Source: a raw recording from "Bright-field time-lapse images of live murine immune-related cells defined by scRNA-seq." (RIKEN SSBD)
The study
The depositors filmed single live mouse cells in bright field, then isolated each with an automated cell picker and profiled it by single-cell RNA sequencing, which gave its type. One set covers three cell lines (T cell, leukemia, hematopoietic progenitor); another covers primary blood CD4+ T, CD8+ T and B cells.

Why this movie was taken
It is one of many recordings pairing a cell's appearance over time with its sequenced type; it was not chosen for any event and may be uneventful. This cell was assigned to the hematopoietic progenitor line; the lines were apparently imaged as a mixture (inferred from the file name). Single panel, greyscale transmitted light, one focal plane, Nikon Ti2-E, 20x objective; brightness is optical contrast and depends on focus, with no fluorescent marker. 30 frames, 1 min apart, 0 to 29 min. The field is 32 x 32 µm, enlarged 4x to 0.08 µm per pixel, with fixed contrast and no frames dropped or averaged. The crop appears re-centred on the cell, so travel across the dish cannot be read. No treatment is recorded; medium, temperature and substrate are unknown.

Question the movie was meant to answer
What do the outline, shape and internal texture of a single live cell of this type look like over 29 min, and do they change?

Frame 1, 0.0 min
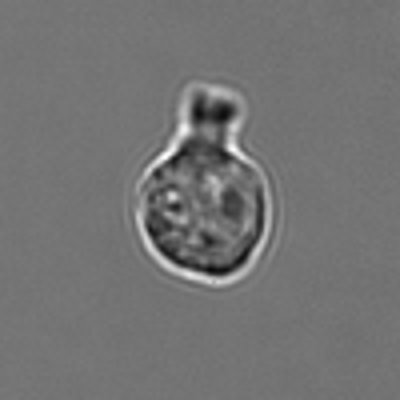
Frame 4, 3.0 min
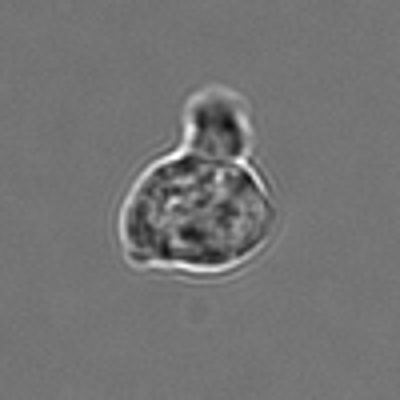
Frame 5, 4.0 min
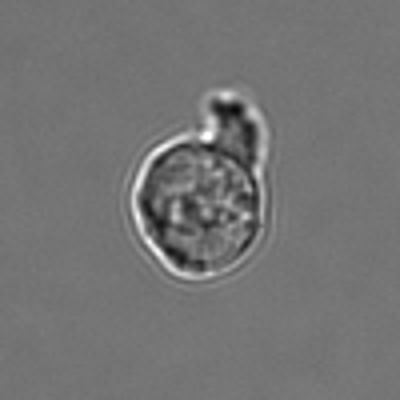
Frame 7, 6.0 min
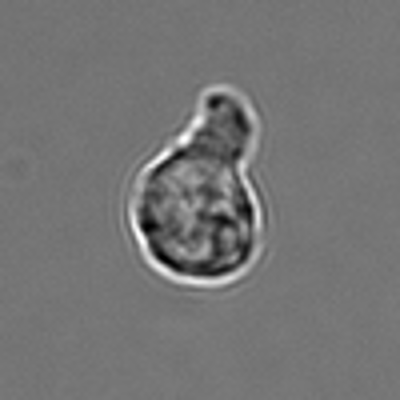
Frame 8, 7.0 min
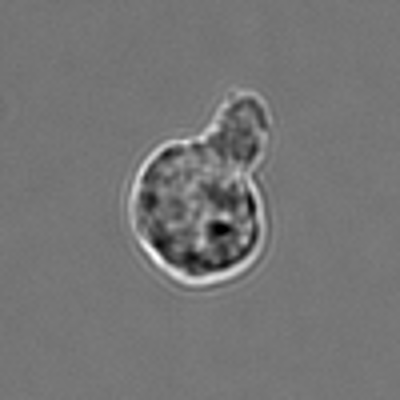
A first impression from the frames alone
The lobe's swings have the size expected from passive thermal rotation of a barely attached cell. Seen: by eye, the lobe's bearing changes by about 20 degrees rms per minute, in both directions, within a sector of about 125 degrees. Established knowledge: Stokes-Einstein rotational diffusion for a sphere about 5.5 um in radius in water gives roughly 0.06 rad^2/min, or about 20 degrees rms per minute about each axis; the lobe and the dish would lower this somewhat. Inference: the swings need no active bending at the neck. Out-of-plane rotation of the same size would also explain why the lobe goes in and out of focus and why the interior texture is lost within a minute. Long runs in one direction (9 to 16 min, 20 to 24 min) hint at some persistence, from activity or fluid drag, but 29 steps are too few to prove it.

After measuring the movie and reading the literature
One lobed cell drifts and turns, perhaps passively
In one lobed blood-progenitor cell the lobe swings by about 21 degrees a minute, within the range expected of a loose object jostled by heat, but the cell also travels about 9 micrometres a minute in a straight line and its swings go with changes in that speed, so heat alone is probably not the full explanation and active movement is not excluded.

Two things come first. The experiments that would separate passive from active turning (fixed cells, beads, inhibitors, second-scale imaging) cannot be run here. And the only other movie where lobe turning could be measured did not repeat the strongest new result.

The observation stands, for one cell. The lobe's bearing changes by 20.7 deg rms per minute (CI 16-25), in both directions, within 122 degrees, whatever the segmentation. Theory for a loose body of this size gives 14-30 deg, depending on lobe, floor and medium. Heat could therefore do it, but such a wide band is weak proof.

Parts of the interpretation fail. Rotation of equal size out of the plane is contradicted if lobe length is fixed: the projected distance stays within 7.6-8.7 um, which free rotation rarely allows. Smaller tilts could still change the lobe's focus. Texture loss does not show rotation, because a nearly stationary T cell loses its texture too. The steps are somewhat persistent (p=0.014), and the spread grows faster than linearly at first.

The background gave new evidence. Its faint detail can be registered, recovering travel. The main cell goes nearly straight at 8.7 um/min. In 3 of 6 movies, one only for nine steps picked afterwards, cells go right and down at 7.9-8.7 um/min; two stay nearly still and one meanders. A shared heading suggests transport rather than crawling. Fixed marks in the optics plus stage drift are not fully excluded.

In the main cell, turns go with forward speed (r=0.65, p=0.0004), as if the body swung about a point 6 um away, near the lobe. Simulated thermal bodies with plausible pivots reach this in under 2% of runs. But the test was chosen after seeing the track, and in plate4_45 it found nothing (13 steps, p=0.2). There the lobe trails the travel, as either a crawling uropod or a dragged lobe would.

Activity is not excluded: the outline changes every minute, points appear and vanish, and rigid rotation was not shown. Lobe base and centroid do turn together, and neck bending does not add to the swings.

Could processing make this? Re-centring cannot create bearing changes; a single focal plane hides tilt and roll; 1-min sampling hides faster motion; bicubic enlargement adds no structure of this size.

Conclusion: swings confirmed in 1 cell; passive turning more likely than not (0.65); heat alone less so (0.25); cause untested. PMC5349612, which I opened, already tracks rotation and travel of rolling leukaemia cells; only this slow, unperturbed case is new. Nothing here extends to progenitor cells in general.

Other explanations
1. Purely thermal (0.25). For: amplitude and range. Against: persistence (p=0.014), coupling beyond simulated thermal bodies; coupling not repeated in plate4_45, which helps this rival.
2. Active swinging or crawling turns (0.3). For: outline not conserved in the lobe frame (residual correlation 0.06; 0.41 um rms change per min) and neck angle sd 11 deg; transient points in frames 4, 21, 25; plate4_45 remodels its lobe and its lobe trails travel; step persistence. Against: base and centroid of the lobe turn together (r=0.99, slope 1.03) and neck bending does not add to the swings (r=-0.21); similar heading in 3 movies; main lobe is sideways, not trailing. Base and centroid moving together would also fit a lobe sliding round the body.
3. Lobe as drag foot or pivot (included in the 0.4). For: a check. Against: no such coupling in plate4_45 (pivot -3.2, CI -10 to 2.6, p=0.2, 13 steps; low power because its lobe is aligned with travel).
4. Segmentation or crop artefact for bearing (<0.03); rotation recovery control 24 for 25 deg.
5. Stage or camera drift instead of travel (0.1): background and speck may both be fixed in the optics. Against: two movies do not drift. Whether movies sharing a plate number were filmed together is unknown.

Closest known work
Nearest: PMC5349612 (passages opened) tracks rotation and travel of single HL-60 leukaemia cells rolling on P-selectin. Same: rotation and travel measured together as evidence on attachment. Differs: imposed flow, adhesive surface, fast imaging, rolling about a horizontal axis. Left as new: only a slow, roughly vertical-axis turning of one unperturbed lobed progenitor compared with thermal theory; the physics is established.
PMC5531424 (passages opened): polarised human CD34+ progenitors with uropods that switch form. Same: lobed progenitors. Differs: hours scale, active motion, no rotation analysis in passages read.
PMC2808253 (passages opened): T cells on ICAM-1 that bleb and turn often; active and adherent.
PMC4328143 (passages opened): confined stable-bleb progenitors at 17 um/min; active.
Searches for thermal rotation of single cells gave colloids, swimmers and trapped cells, no direct match in titles or abstracts; absence from ten searches is weak evidence.

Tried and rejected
Texture as a test of rigid rotation: main match 0.37 against 0.33 for distant frames; 0.23 at the lobe's own angle, no better than at zero. It works on a synthetic rotation and on plate2_58 (0.76, 9 deg or less per step), but the nearly stationary T cell also matches poorly (0.42 against 0.36), so lost texture does not show rotation. 
Conserved outline in the lobe frame: none. 
'Attachment and lack of rotation go together': dropped, since only one stationary cell could be measured and by another measure than the lobe. 
Coupling in plate4_45: not found. 
Shared camera pattern between movies: none convincing. 
Weathervane turning towards trailing in main: weak (r=-0.27). 
False jumps at unlinked steps in a check were removed in checks. 
Gravity keeping the lobe flat: not tested.

